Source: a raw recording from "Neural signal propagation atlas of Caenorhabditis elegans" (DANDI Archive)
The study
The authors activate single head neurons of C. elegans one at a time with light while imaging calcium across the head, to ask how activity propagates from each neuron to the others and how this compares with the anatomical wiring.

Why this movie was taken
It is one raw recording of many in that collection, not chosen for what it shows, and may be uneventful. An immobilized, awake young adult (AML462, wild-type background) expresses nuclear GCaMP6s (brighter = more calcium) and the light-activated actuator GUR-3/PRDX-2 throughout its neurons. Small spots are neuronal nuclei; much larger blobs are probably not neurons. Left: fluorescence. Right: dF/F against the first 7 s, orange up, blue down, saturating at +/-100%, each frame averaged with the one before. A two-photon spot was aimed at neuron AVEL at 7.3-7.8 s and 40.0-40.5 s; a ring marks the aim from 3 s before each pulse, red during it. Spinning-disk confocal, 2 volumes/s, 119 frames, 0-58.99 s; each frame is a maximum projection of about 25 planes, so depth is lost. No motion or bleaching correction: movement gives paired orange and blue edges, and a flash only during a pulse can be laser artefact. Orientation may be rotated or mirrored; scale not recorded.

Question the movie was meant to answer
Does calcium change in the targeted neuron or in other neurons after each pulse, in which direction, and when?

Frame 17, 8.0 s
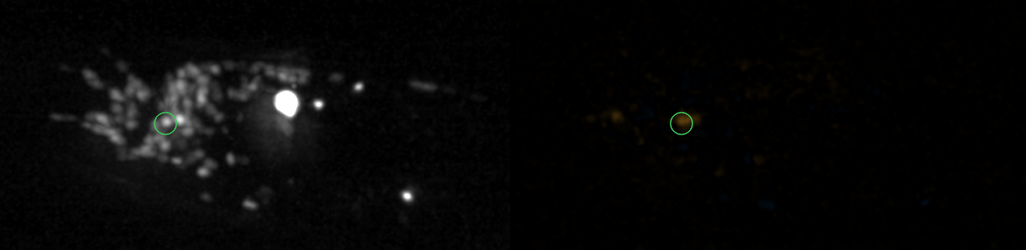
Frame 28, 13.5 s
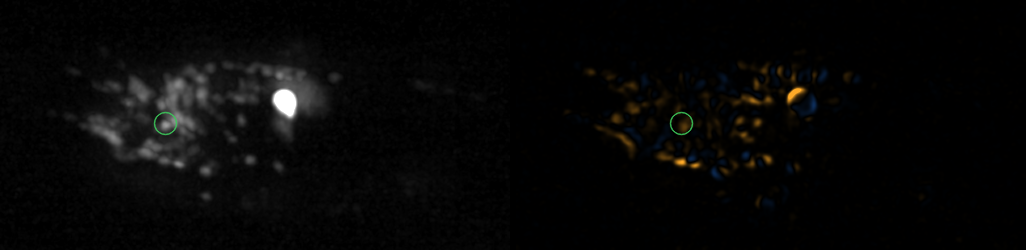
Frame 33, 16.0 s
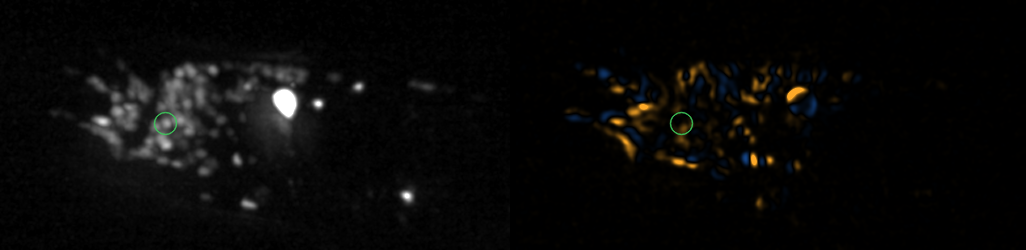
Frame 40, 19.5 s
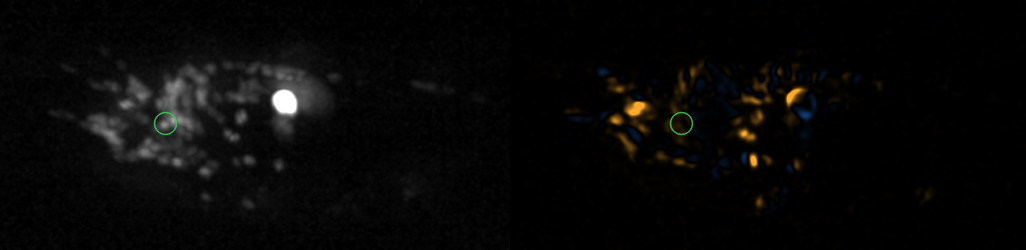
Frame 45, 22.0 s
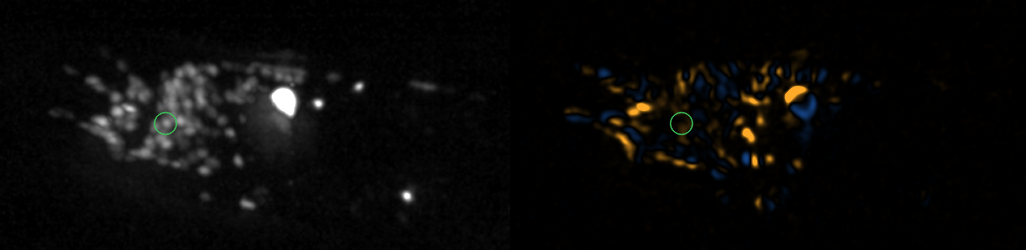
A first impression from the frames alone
One distant neuron brightens briefly within about a second of each AVEL pulse. Seen: with the head almost still, this nucleus brightens several-fold at 8.5-12.5 s and again at 40.5-44.5 s. An isolated excess sits at the same spot at 10.0 s and 42.0 s, without a new matching decrease. It is several cell widths from the aim. Inference: it is probably recruited by AVEL, through a synapse, a gap junction or a short relay. Caveats: there are only two trials, and displaced neighbours fill this same spot whenever the head shifts, so responses during movement cannot be read.

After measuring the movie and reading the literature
Distant dim neuron lights after both AVEL pulses
In one worm, a dim and unidentified nucleus about a dozen nucleus-widths from the targeted neuron AVEL brightened for about four seconds after both of two light pulses, but two trials and flattened images cannot prove that AVEL caused it.

AVE is a premotor interneuron for backward movement. In this worm AVEL was stimulated twice, and one dim nucleus well behind it brightened after 2 of 2 pulses. That observation holds. That AVEL caused it is not tested: the z-resolved trace, further AVEL pulses, off-target pulses and the cell's colour identity were not available.

The cell sits between a bright oval nucleus and a round one, about 12 nuclear widths from the aim. Alternate frames sample depth differently, so I fitted the three nuclei separately in each series. Before pulse 1 the cell is nearly absent (0-2.8 counts); it reaches 20 at 8.5 s and about 7 by 12.5 s. Before pulse 2 it is at 0.4; it reaches 26 at 41.5 s and about 6 by 45 s. The image strips show a separate body.

Movement is a real hazard. From about 13.5 s and after 45 s neighbours fill the spot, and movement starts within both decays. In 81 clean frames outside the responses, two exceed 5 counts: the tail of pulse 2, and 56.5 s, which I read as a doubled neighbour. A whole-head test ranked the cell first after each pulse (joint 1.10, next 0.27); still-period shams gave at most 0.27. Sliding both pulse times together, the true timing ranked 2nd of 119 offsets, not corrected for choosing the cell.

One result weakens the case. After both pulses depth-sensitive nuclei also changed: oval and round by 11-19% in their bright sweeps, and a remote nucleus by 15-19%, though that one was already falling. A small depth shift may therefore accompany the pulses. It would have to hide the cell before and reveal it in both sweeps while two other nuclei stay steady, so I think it unlikely (about 12%). A maximum projection discards depth, so this display could in principle produce the effect. Averaging could not, because I used the unaveraged left panel. The one-minute excerpt limits the count to two trials.

A bright nucleus beside AVEL also rose and may be the true source or a relay. Synapse, gap junction and peptide cannot be separated. Ventral is probably up (inference), placing the cell laterally or dorsally; I could not name it.

None of five other movies is recorded as stimulating AVE, so replication is untested. Evoked responses are what the source study measures; the nearest result is AVER driving AVAR, and its atlas may already contain this pair. What is left is one unnamed cell, in one worm, after two pulses: probably real, of a known kind and modest in interest.

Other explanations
1. A small depth shift brings a hidden nucleus into view: about 12%. For: after both pulses the oval and round change by 11-19% in their bright sweeps, the oval doubles in its dim sweep, and remote (251,203) dims 15-19%. Against: the middle cell rises from about 1 to 20-26 counts and similarly in both sweeps; (276,166) and (206,197) do not change consistently; (251,203) shows no relation to the middle cell in quiet frames (r -0.08) though it ranged over 40-75 counts. Part of the oval and round change may be fit cross-talk, which cannot explain (251,203). Only the raw stack settles this.

2. Sideways movement or a displaced neighbour: about 4%. For: later movement of 3-7 px fills this spot and doubles nuclei. Against: between the last pre-pulse frame and the peak the common shift changes by well under 1 px and the residual stays at baseline.

3. Spontaneous activity that happened to follow both pulses: about 8%. Against: timing rank 2 of 119 and very little spontaneous activity reported at this power. For: two trials and post hoc choice of cell.

4. Laser flash or direct off-target excitation: about 2%. Against: the signal grows after the pulse, lasts seconds and lies about 83 px to the side.

5. Within the evoked reading, a relay from the co-active nucleus at (178,119), or worm light sensing, instead of AVEL: about 20% of that share. No off-target control is in this clip.

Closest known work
Nearest: PMC10632145 (opened, passages only). Same recordings and method; AVER evokes AVAR transients (Fig. 1f caption). Left as new here: only that an unidentified, dim cell at the rear of the head rose after 2 of 2 AVEL pulses. PMC11228852 (opened, passages only): the strain and its coelomocyte marker; no AVEL response in the passages read. PMC5780044 (search abstract only, not opened): AVA and A-class motor neurons, a related circuit. PMC12124738 (search abstract only, not opened): ALA inhibits AVE, the opposite direction.

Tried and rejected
Fixed-spot brightness fails after 13.5 s because the oval moves into the spot (odd trace up to about 75 counts); replaced by the three-Gaussian fit. That fit fails in doubled frames (19.0, 24.0, 32.0, 55.0 s), which were excluded; one at 56.5 s passed the cut and counts against it. A local-maximum scan missed the known nucleus, so its negatives were discarded; the pixelwise rank test finds it. That test gives false hits in moving periods and many low-score hits in worms 41 and 86, so single-pulse hits there are not interpreted. My first statement that the neighbours keep their brightness was too strong and was narrowed after a check.

